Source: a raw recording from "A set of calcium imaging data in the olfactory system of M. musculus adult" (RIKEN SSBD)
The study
In vivo two-photon GCaMP imaging of the adult mouse olfactory system (sensory neuron cell bodies, their axon terminals in glomeruli, and mitral/tufted cells), comparing activity during nasal airflow (natural breathing, artificial sniffing or continuous flow) and during odors at several dilutions.

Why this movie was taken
It is one recording of many in that collection, not chosen for what it shows, and may be uneventful. A living, tracheotomized mouse is imaged in the olfactory bulb; GCaMP3 is in mitral/tufted cells (dendrites in glomeruli, inferred). Odor: cineol 1:100 (dilution inferred from the file name). Artificial sniffing, one cycle per 0.6 s (inferred). Stimulus times are not recorded; onset near 55 s is inferred from other trials, offset unknown. Both panels show the same 509 x 509 µm field. Left: fluorescence in gray. Right: dF/F against the 48-53 s mean; black no change, red +30%, yellow +80%, white +150% or more, blue -25%, cyan -50%. 88 frames, 0.429 s apart, cover 39.9 to 77.3 s of an 81 s recording. Limits: 3-frame running mean, spatial smoothing, detector offset not subtracted, no motion or bleaching correction; too slow to resolve sniffs, so flicker or banding may be aliasing.

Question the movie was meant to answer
Does fluorescence in this field change around the inferred odor time and, if so, where, in which direction and for how long?

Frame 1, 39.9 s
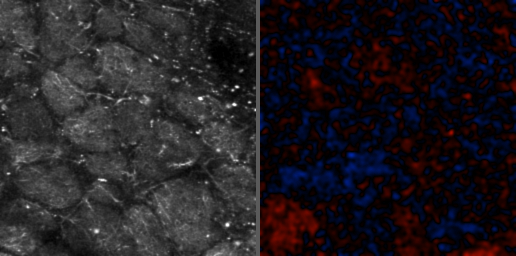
Mitral and tufted cells, the output neurons of the olfactory bulb, fill this field with their GCaMP3-bearing dendrites. Each rounded, faintly fibrous territory is probably one glomerulus, where apical dendritic tufts meet axons of sensory neurons that share a single odorant receptor. The darker seams between them would hold the largely unlabelled periglomerular cells and glia, while thin bright processes cross from one territory to the next.

In other work, glutamate from the sensory axons depolarizes the tufts and raises their calcium, while local interneurons restrain both the axon terminals and the tufts. Airflow alone can also drive sensory neurons, many of which respond to mechanical pressure, so artificial sniffing may keep some glomeruli active without odor. Cineol will test which glomeruli are excited or suppressed on top of that drive.

About 15 s before the inferred odor onset, the network shows only weak, patchy activity. Most tissue fluctuates within noise around the later 48-53 s reference, but a glomerulus-sized patch at one edge sits modestly above it and a neighbouring band slightly below. Such coherent patches suggest ongoing, glomerulus-specific calcium changes, perhaps airflow-driven, though sniff aliasing or slight tissue motion could contribute. None can be an odor response if the inferred timing is right.

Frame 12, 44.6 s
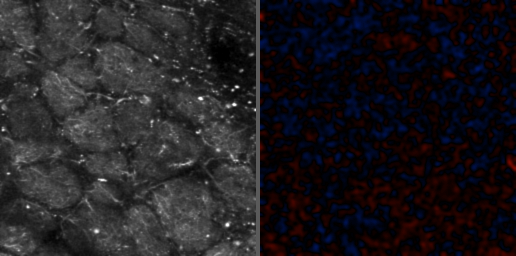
The glomeruli remain in their airflow-driven resting state, and no lasting change develops. The edge glomerulus that was nearly 10% above reference at 39.9 s falls back within half a second, rises weakly around 41.6 s and again over part of its outline at 42.5-42.9 s, then fades. Its neighbours dip by about 4-8% near 40 s and again at 42.0-43.3 s, the left central glomerulus sags by about 4% between these dips, and by 44.6 s only weak, diffuse fluctuations remain.

A 0.6 s sniff sampled every 0.43 s should reappear as a false 1.5 s wave, cut to about a fifth by the frame averaging. The edge glomerulus's rises, roughly 1.5 s apart, fit such a sniff-locked signal, which would really be several times larger. Mitral and tufted dendrites there may gain and lose calcium with each sniff. The neighbours' broader dips outlast half such a wave, so slower changes in receptor input or local inhibition are more likely there. The opposite signs do not establish that one glomerulus suppresses another. This fluctuation is the background any cineol response must outlast.

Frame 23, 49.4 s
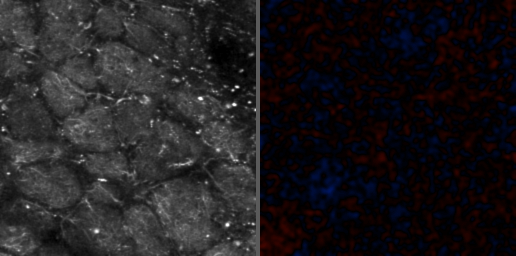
The glomeruli stay in their pre-odor state, each drifting weakly with no sustained excitation or suppression. One large oval glomerulus hovers within about 3% of reference until 45.9 s. It then sinks by about 4%, and at 46.8 s the dip largely fits its outline. By 48.5 s it has mostly recovered, and only one side is faintly low at 49.4 s. Its mitral/tufted tufts probably share a brief fall in airflow-driven input or a rise in local inhibition. Neighbouring patches dip at shifting times, and a few pinpoint changes follow small structures.

The edge glomerulus brightens weakly again at 45.9 s and at 48.9-49.4 s, by about 4%, which is compatible with a sniff-locked signal seen through slow sampling. The oval dip lasts longer than a sniff cycle or its 1.5 s aliased image, so slower spontaneous drift probably dominates there. The calm at 48.5-49.4 s is partly built in, because these frames contribute to the reference itself.

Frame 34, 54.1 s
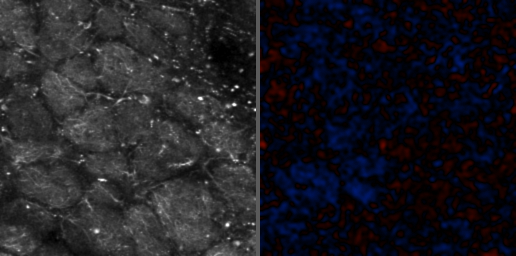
Just before the inferred odor onset, the glomeruli show brief, separate calcium events, then a broader mild decline. At 50.2 s a small wedge-shaped glomerulus beside the large oval one rises about 12%, the clearest focal signal so far and largely confined to its outline. It has mostly faded by 51.1 s and is below reference by 51.5-51.9 s, while the oval glomerulus peaks about 5% up at 51.5 s and is still weakly raised. By 52.4 s both are low.

The confinement suggests that tufts sharing one glomerulus fired together. In other work, external tufted cells burst spontaneously and synchronize within a glomerulus; airflow-evoked input could also contribute.

From 52.4 to 54.1 s several glomeruli stay about 3-7% low, including the oval, wedge-shaped and nearby ones. Activity may be sagging after the earlier rises, perhaps through local inhibition, but those rises also lifted the reference, and slow drift or bleaching could add to the dip. Because it begins before about 55 s, it is not readily attributed to cineol and must not be counted as odor-evoked suppression.

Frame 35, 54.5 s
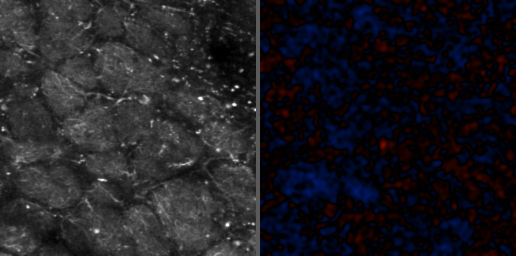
The mitral/tufted network is still in its pre-odor state, and its mild decline is narrowing rather than spreading. The large oval glomerulus and its wedge-shaped neighbour stay about 5-7% below reference, while the small glomerulus just above the wedge, low at 54.1 s, is largely back near it. This uneven recovery argues against bleaching or focus drift as the sole cause. Across the pre-odor period the corner glomerulus, the oval and a few others carry a weak ripple near 0.66 Hz, about 1-2% as displayed. That is where a 0.6 s sniff should appear at this sampling rate, and the ripple fills glomeruli, so these tufts are probably driven by airflow at rest. The present lows last too long to be that ripple and more likely reflect slower changes in input or local inhibition.

One pinpoint rise persists near a dark seam between central glomeruli. It could be a juxtaglomerular cell body or a dendrite firing alone, but slight movement or the low baseline there could also produce it. Its persistence is weak evidence, because neighbouring frames share most of their averaged data.

No glomerulus shows a new coherent rise, so nothing here marks the arrival of cineol.

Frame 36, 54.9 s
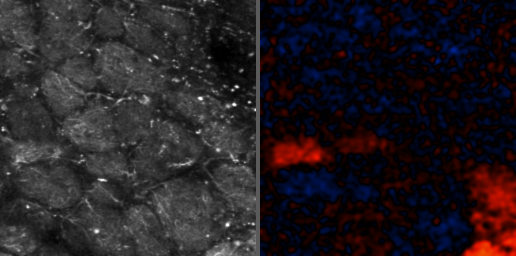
Cineol input has probably reached the bulb: mitral/tufted tufts in a few glomeruli now gain calcium together, in the first response clearly larger than the earlier fluctuations. Within one frame, a flattened glomerulus near one edge and a group at the opposite edge and corner rise about 15-35%, and part of a central glomerulus rises weakly. The large oval glomerulus stays modestly low and the big glomerulus beside the active edge group does not rise, so this is not a general brightness change.

The likely cause is that cineol activates only some receptor types, whose sensory axons release glutamate onto these tufts. The timing fits the inferred onset.

The central rise stops along a straight line across its glomerulus, suggesting the response began partway through a scan; the quiet upper field may simply have been sampled too early. The large central glomerulus, much of it scanned after that line, has not risen, so it probably lags or responds more weakly. Frame averaging also blurs onset and dilutes amplitude. The low oval was already low, so cineol suppression is not shown.

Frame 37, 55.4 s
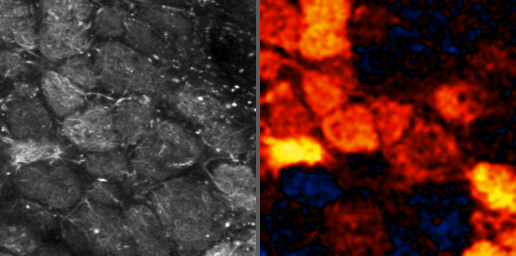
Cineol now drives a broad but selective set of glomeruli, and the response is growing steeply. Within 0.43 s the flattened edge glomerulus climbs from about 20% to roughly 75-100%, the opposite edge group reaches about 60%, and many central and upper glomeruli that were quiet at 54.9 s rise about 30-60%. The central glomerulus now responds across its whole outline, which supports the earlier idea that the straight cutoff came from scan timing.

The calcium gain fills whole glomeruli and largely spares the seams, as expected if tufts sharing one receptor's input are excited together. A large upper glomerulus stays near baseline directly beside strong responders, so this is not a global brightness change or tissue shift. Differing amplitudes probably reflect receptor affinity and local inhibition.

The large oval glomerulus remains about 5% low, its dip now matching its outline. Lateral inhibition or loss of airflow-driven input could hold it down, but it was already low before the odor. Frame averaging still hides the true rise speed.

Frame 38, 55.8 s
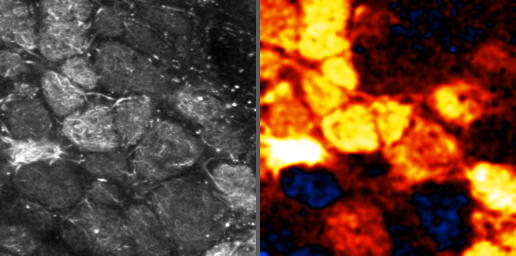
Cineol excitation is still building, and the glomeruli now separate more clearly by strength and timing. The flattened edge glomerulus reaches about 150%, the top of the scale. Many central and upper-left glomeruli roughly double their rise to about 75-90%. A small glomerulus among them catches up from about 20% to above 90%, and the opposite edge group keeps pace, passing 100%. Later or weaker input, perhaps from lower-affinity receptors, could explain the laggards, including a lower glomerulus only now rising clearly to about 25%.

The large central glomerulus, at about 40%, responds unevenly, strongest in parts of its margin, so its tufts may not all share equal input.

Beside the edge group, the big glomerulus changes from patchily to more coherently low, but by only about 4%. The oval glomerulus also stays low, by about 6%. Interneurons recruited by active neighbours could be inhibiting these tufts, or their ongoing airflow-driven input could have fallen. Both dips are as small as the pre-odor drifts and must outlast them to count as suppression.

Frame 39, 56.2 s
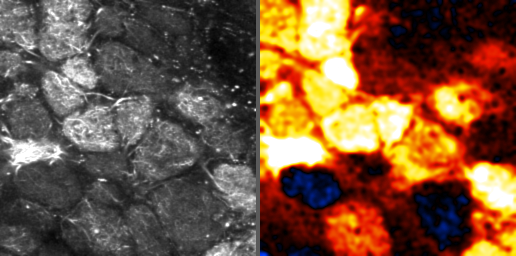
Cineol excitation is still rising in most responding glomeruli, but the group at the edge is slowing, gaining about 25 points after more than 40 in each of the two previous frames. A small round upper glomerulus now reaches the 150% ceiling, the central pair climbs to roughly 120-135%, and the lower late glomerulus gains modestly to about 45%. Because each frame blends three, the edge group's calcium probably jumped to its peak within about one frame, whereas the right-hand central glomerulus took longer. Tufts in the edge group may have reached a balance between sensory input and local inhibition sooner. Much of the apparent ramp elsewhere is a fast step blurred by averaging, so slow calcium build-up is not shown.

The large central glomerulus strengthens throughout but keeps its patchy margins, which supports uneven input or tuft density within it. The large upper glomerulus, earlier near baseline, now shows a faint rise toward its lower side; weak input or light scattered from bright neighbours could explain it.

The oval and big glomeruli stay about 6% and 3% low while their neighbours rise, consistent with inhibition or reduced drive, though the oval's dip still predates the odor.

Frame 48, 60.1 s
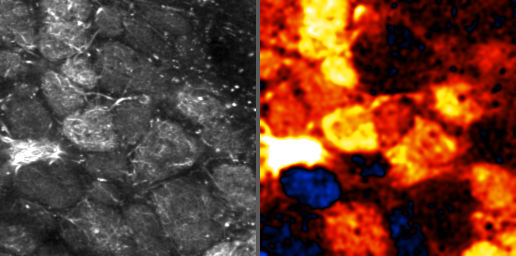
Cineol responses peak around 56-57 s and now separate by duration: some glomeruli lose calcium quickly while others hold it. In the central pair, the right-hand glomerulus falls from about 145% to 30%, mostly between 57.5 and 59.7 s, while its direct neighbour still has about 70% of its 119% peak increase left as an 80% rim around a weaker core. The edge group also loses most of its rise, falling from about 130% to 45%, and one upper-left glomerulus more than halves. The flattened edge glomerulus stays at the scale ceiling, so a partial fall there would be hidden, and the lower late glomerulus eases to just under 40%.

Such different time courses across one seam argue against bleaching or focus drift. Receptor-specific adaptation of sensory axons and growing interneuron inhibition probably contribute. Odor offset could also start the decline, but the persistent responders suggest input continues.

The wedge-shaped glomerulus and tissue around it rise briefly to almost 20% at 58.8-59.2 s and fall to 5% by 60.1 s, while strong neighbours decline. Late, short-lived input is possible, though it also flared before odor.

The oval glomerulus deepens to about 10% below reference, strengthening the case for sustained suppression despite its earlier dip. The big glomerulus returns near baseline. A narrow glomerulus beside it turns slightly low from about 58.8 s.

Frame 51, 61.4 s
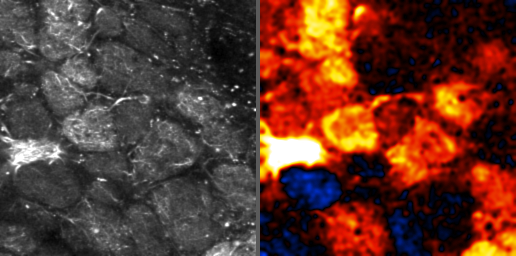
Cineol excitation is fading slowly and unevenly, with the fast losses now largely over. The right-hand central glomerulus slips from about 30% to 20%, the large central one from roughly 47% to 36%, and the small round upper one (100% to 70%) and the edge group (47% to 32%) also weaken. The left central glomerulus falls from about 70% to 57%, so it is persistent only relative to its neighbour; the lower late one eases to about 30%, and the flattened edge glomerulus is still at the ceiling. This spread probably reflects differing receptor adaptation and inhibition, though GCaMP3 decay after an unrecorded odor offset could contribute.

A thin process arching over the fading right-hand glomerulus keeps its calcium rise near 45%. It probably belongs to a cell whose tuft lies in another glomerulus, such as the more persistent neighbour, so its activity follows that input instead.

The oval glomerulus holds its roughly 10% dip, and its narrow counterpart deepens slightly to about 6% low. The big glomerulus stays at reference within noise, so it gives no support for suppression.

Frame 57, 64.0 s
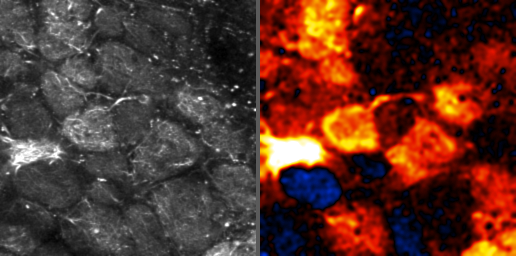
Cineol excitation keeps decaying, now mostly as a slow sag, with one glomerulus losing calcium faster. The small round upper glomerulus drops from about 70% to 45%, mostly by 62.3 s. The brightest upper-left glomerulus loses about a fifth of its rise, its weaker neighbours lose more, and the large central glomerulus hardly changes. The flattened edge glomerulus remains at the ceiling.

The left central glomerulus holds about 65% around its margin while its core sits near 45%. Its tufts may not share one time course, perhaps because sensory input or inhibition differs within it. The arching process still runs into this persistent margin and keeps its rise, which supports the idea that it follows this glomerulus's input.

The oval and narrow glomeruli stay steadily low, by about 10% and 6%, so suppression now outlasts every pre-odor drift, though the oval's dip began before cineol. The small glomerulus below the central pair rises a few percent around 62.3 s and is back at reference by 63.5 s, which looks like ongoing fluctuation.

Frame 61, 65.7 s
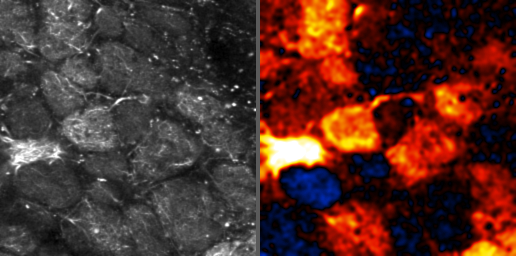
Cineol excitation continues its slow sag, with no abrupt end to the response. The left central, large central and small round upper glomeruli each lose only a little calcium, the lower late one barely changes, and the flattened edge glomerulus stays at the ceiling. Several tufts therefore still carry elevated calcium about 10 s after the first rise, probably from continued but adapting sensory input.

The weakly driven tissue changes little: the big glomerulus and the one beside the large central glomerulus hover within about 3% of reference, and the large upper glomerulus loses its faint rise. The corner glomerulus that fluctuated before odor instead sinks to about 5-8% low. Waning airflow-driven input or recruited inhibition could explain this, and slow bleaching may add to it.

The oval glomerulus holds its coherent 10% dip. The narrow one stays low until 64.8 s, then breaks into patches at 65.3-65.7 s as it moves to within about 2% of reference. A two-frame change is no larger than ongoing fluctuation, so it cannot yet show that suppression there has ended, but the oval remains the stronger candidate.

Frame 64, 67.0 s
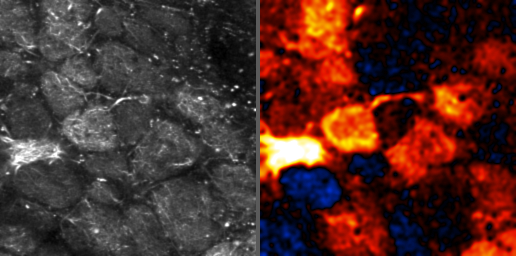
Cineol excitation persists about 12 s after the first rise, but the fast decay is over and most responding tufts now lose calcium only slightly. The left central glomerulus keeps its stronger margin near 60% around a core near 45%, and the arching process stays raised by about 40% above the right-hand glomerulus, which is nearly back to baseline. This continues to fit the process sharing its persistent neighbour's input. The flattened edge glomerulus remains mostly at the ceiling.

Most of the change is in the weakly driven glomeruli. The wedge-shaped one rises briefly to about 10% at 66.6-67.0 s, a modest flare like its earlier ones. The large upper one turns faintly low along its lower side. Shifting inhibition or airflow-driven and spontaneous firing could explain such small, uncoordinated moves. The narrow glomerulus is again about 5% low from 66.1 s, so its apparent recovery at 65.7 s was only a fluctuation.

The oval glomerulus holds its dip near 10%, and the small one below the central pair is coherently low by about 5%, though it has wavered before.

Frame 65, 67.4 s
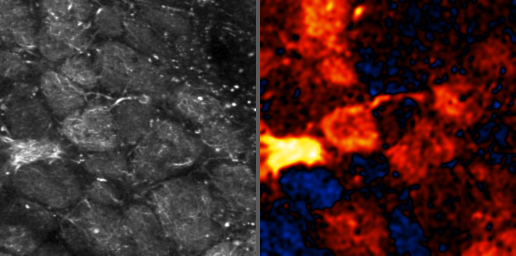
Cineol drive is probably ending: after seconds of slow sag, the excited glomeruli lose calcium together within one frame. The flattened edge glomerulus comes off the ceiling to roughly 95-130%. The left central one falls from about 47% to 30%, and the large central one, the edge group and the lower late glomerulus each lose about a third of their rise. This shared step, unlike the staggered losses near 58-60 s, fits odor offset about 12 s after onset. Sensory axons would release less glutamate and tuft calcium would be cleared, so the earlier sag was more likely adaptation or inhibition during continuing odor. The step is far larger than any sniff-locked ripple left after frame averaging, but one frame still needs confirmation.

The oval glomerulus stays coherently low and changes by only about 2%, which argues against general dimming. Any inhibition there has not clearly lifted.

The arching process dims too, along with the glomeruli at both of its ends, so its timing cannot show which one houses its tuft.

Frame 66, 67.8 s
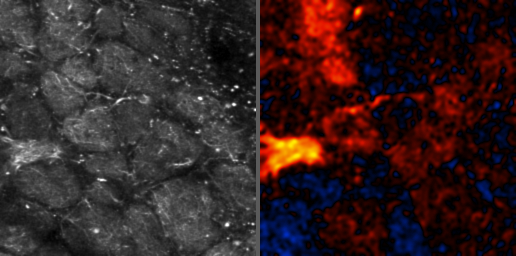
Cineol drive has most likely stopped, because the shared fall continues for a second frame. The left central glomerulus drops from about 30% to 10%, the large central one to roughly 8%, and the edge group nearly to baseline. With sensory axons presumably releasing less glutamate, the tufts would clear their calcium; GCaMP3 decay and frame averaging stretch the apparent fall.

The flattened edge glomerulus still holds about 50-75%, and the upper-left group declines more slowly, perhaps because of stronger remaining input or slower clearance.

The arching process dims less than the left central glomerulus and can now be followed along its upper margin. Part of that glomerulus's persistent rim may therefore be this dendrite, rather than uneven input to the tufts.

The oval glomerulus's dip weakens to about 3% and becomes patchy as its neighbours quieten, as expected if inhibition is lifting or its own drive is returning, but one frame is not enough. The narrow glomerulus stays low, so any release is not general.

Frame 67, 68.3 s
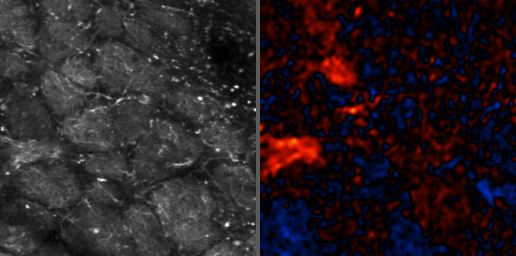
Cineol excitation is collapsing for a third frame, as expected after odor offset. The flattened edge glomerulus falls from about 50-75% to 15-35%, the top of the upper-left group drops from roughly 25% to 8%, and the left and large central glomeruli are near baseline. The small round upper glomerulus falls least, holding about 23%, so its tufts may clear calcium more slowly or keep some input.

The arching process keeps a focal rise near 40-50% along the left central glomerulus's upper margin although the tuft beneath is quiet. That supports this part of the rim being a separate dendrite, and weakens my idea that the process simply follows that glomerulus's input. Slower clearance in a thick dendrite could also explain it.

The oval glomerulus is now at baseline, consistent with inhibition lifting or airflow-driven input returning after offset, though its dip began before odor. The narrow glomerulus remains low.

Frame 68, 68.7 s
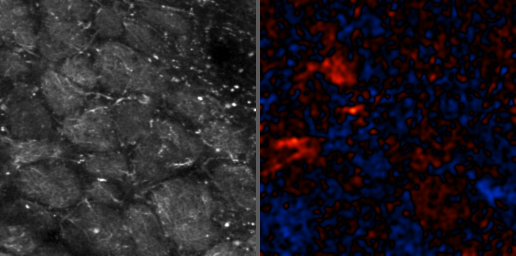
Cineol-evoked calcium is nearly cleared, and a fourth frame of decline makes odor offset the most likely explanation. The flattened edge glomerulus falls from about 26% to 11% overall, and its remaining signal, about 25%, lies mostly along strands that resemble its brighter fibres. Thicker dendrites may clear calcium more slowly than fine tuft branches, although the unsubtracted detector offset also understates changes in dim tissue.

The small round upper glomerulus falls to about 16%, while most of the neighbouring upper-left group reaches baseline. Its slower loss suggests lingering sensory input or slower clearance. The arching process keeps its focal rise near 40% above a left central tuft that is now at or slightly below reference, further favouring a separate dendrite.

The oval glomerulus stays at baseline for a second frame, so its dip has held off since the excitation collapsed, consistent with released inhibition or restored drive. Mild lows of about 5% appear or persist elsewhere, including the small glomerulus below the central pair; post-odor undershoot, ongoing fluctuation or bleaching could each contribute.

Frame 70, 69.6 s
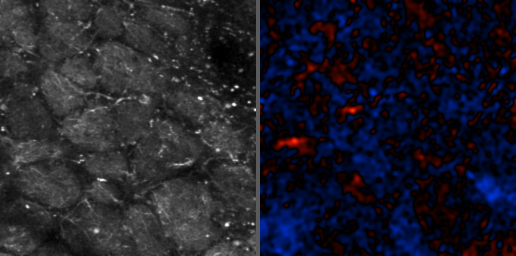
Cineol excitation has essentially ended in the tufts, and the bulb is settling slightly below its pre-odor level. The small round upper glomerulus, the slow one, falls from about 16% to 5%, so its lag was probably delayed clearance or fading input rather than lasting drive. The flattened edge glomerulus loses its lower strand and keeps up to about 30% along its upper one. The arching process also barely fades, near 30-35%. Both remnants are thin and dendrite-like, which supports slower calcium clearance in thicker dendrites, or lingering firing of a few cells.

Weak lows of about 2-5% now spread across the upper and central glomeruli, and lows near 10% hold in the corner glomerulus and at the opposite edge. Post-odor inhibition or reduced airflow-driven firing could cause the deep, glomerulus-shaped lows; bleaching or slight focus drift could account for the shallow, broad part.

The oval glomerulus stays within about 3% of baseline, so its dip has not returned. The wedge-shaped glomerulus beside it rises weakly and patchily, by about 3%, perhaps spontaneously as at 50.2 s, though this is barely above flicker.

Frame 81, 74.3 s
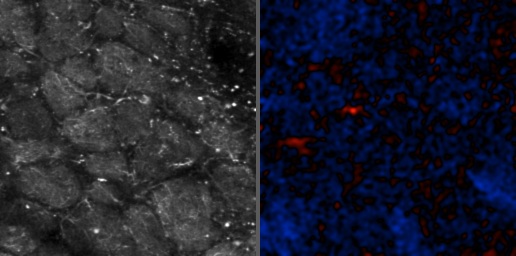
The bulb has returned to a low, fluctuating state after cineol, with no renewed excitation. The wedge-shaped glomerulus fills most of its outline at roughly 7% by 70.4 s and is at or below reference from 71.3 s. This supports brief spontaneous or airflow-driven tuft activity, as at 50.2 s. The small glomerulus above it, about 9% low until 70.9 s, recovers to reference by 71.7-72.6 s. The oval glomerulus dips by about 7% at 71.7 s, then recovers, so its sustained dip during odor has not returned.

The flattened edge glomerulus's strand fades slowly, from about 30% to 15-20% at its brightest. The arching process's focal signal weakens around 71.3-73.0 s, then partly recovers to near 25-30%. Slow clearance alone does not explain that return; intermittent dendritic firing fits better, while sideways tissue drift looks too small, though a focus change is possible.

The edge glomerulus beside the big one stays coherently low by about 9% while the big one remains near reference. Local post-odor inhibition or reduced input is plausible, and uniform bleaching is not a sufficient explanation. Bleaching or focus drift may still contribute to the broader mild lows in the upper glomeruli.

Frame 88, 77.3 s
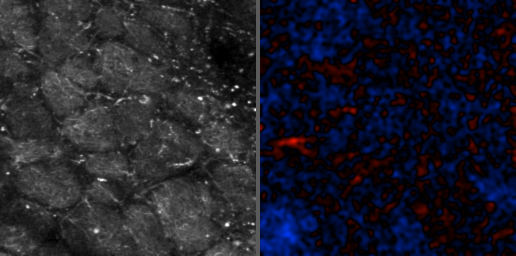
The bulb remains in its fluctuating post-cineol state, with separate glomeruli rising and sinking but no renewed odor-like excitation. The oval glomerulus dips within its outline by 75.2 s, by about 11%, then is half back by 76.0 s and near reference by 77.3 s. This matches the depth of its dip during cineol, so its tufts can fall together just as far after odor; within this trial only the long duration during cineol favours evoked suppression. The wedge-shaped glomerulus rises by 2-3% at 76.0-76.4 s and fades by 76.9 s, while the big one stays at reference. Spontaneous firing, airflow-driven input or local inhibition could produce these uncoordinated changes.

The flattened edge glomerulus's strand stops fading and ends near 25-30% at its brightest, about 10 s after the collapse. Slow clearance, which I favoured, no longer explains it well. Continued dendritic firing fits better, because sideways tissue drift is too small to produce it; a slight focus change remains possible. The arching process weakens to a faint remnant. The corner glomerulus sinks further, to about 13% low, while the oval and wedge-shaped glomeruli are near reference, so uniform bleaching is not the explanation.

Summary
Odor-activated sensory axons excite mitral/tufted tufts within receptor-specific glomeruli, while local interneurons can restrain them. From 39.9 to 54.5 s, the glomeruli showed only weak, separate fluctuations. In a few, including the oval and corner glomeruli, a ripple near 0.66 Hz fits the 0.6 s artificial sniffs as slow sampling would show them, so airflow probably drives these tufts at rest. At 54.9 s a few glomeruli gained calcium, and by 55.4-56.2 s many did, from about 40% to at least 150%. Cineol probably engaged several receptor types.

The responses then diverged. The right-hand central glomerulus lost most of its rise by 59.7 s, its direct neighbour declined slowly, and the flattened edge glomerulus stayed largely at the scale ceiling until about 67 s. Adaptation and inhibition that differ between glomeruli probably explain this spread. The wedge-shaped glomerulus rose briefly near 59 s. The oval glomerulus stayed about 5-10% low.

From 67.4 s the excited glomeruli fell together, as expected at odor offset, and the oval returned to reference by 68.3 s. Tuft excitation had essentially ended by 69.6 s. Weak fluctuations, lows near 10% in the corner glomerulus and at the opposite edge, and two dendrite-like remnants followed.

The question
The movie answers clearly that fluorescence changes near the inferred odor time. Increases begin at 54.9 s, spread by 55.4 s and fill selected glomeruli; the strongest last about 12-13 s, and the collapse runs from 67.4 to 69.6 s. Frames at 61.4 and 67.8 s show their selectivity and loss. Two repeat trials of the same field give almost the same response map, rising and collapsing within about half a second of these times, so the excitation is tied to the stimulus rather than to chance activity. The oval glomerulus decreases through most of this period. Its dip began before cineol and a brief one as deep follows it, but in the repeats the oval also sinks, by about 3-5% on average, and recovers as the excitation ends, so evoked suppression is probable though small. Without recorded stimulus times or an odor-free control, cause is still inferred. Averaging blurs timing, the unsubtracted offset understates changes, and the display ceiling hides the largest peaks.

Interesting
1. Two adjoining central glomeruli respond similarly at first, then separate by 59.7 s, and do so again in both repeats. Receptor-specific adaptation or local inhibition could shorten one response. The divergence is well supported; its cause is unknown. Imaging sensory axon terminals and tufts together, with and without GABA receptor blockers, would separate the two.

2. The oval glomerulus stays low beside the most strongly excited one and recovers as that excitation collapses. This could be lateral inhibition, but the oval carries the sniff-like ripple at rest, so cineol may instead reduce its airflow-driven input. In other work, suppressed mitral/tufted calcium was nearly always accompanied by reduced glutamate input, with little sign of lateral inhibition [PMC8059884]. My confidence in suppression is moderate, in its cause low. Imaging glutamate and calcium together, with blank trials and silenced interneurons, would test it.

3. The arching process keeps its signal above a quiet tuft at 68.3-68.7 s and partly recovers after 73.4 s, while the flattened glomerulus retains a raised strand at 77.3 s. The same remnants outlast the tufts in both repeats, and sideways drift is too small to create them. Individual dendrites may stay active after their surroundings quieten. My confidence is moderate to low, because focus change or slow clearance could contribute. Faster imaging with sparse labelling could trace each dendrite to its cell and tuft.

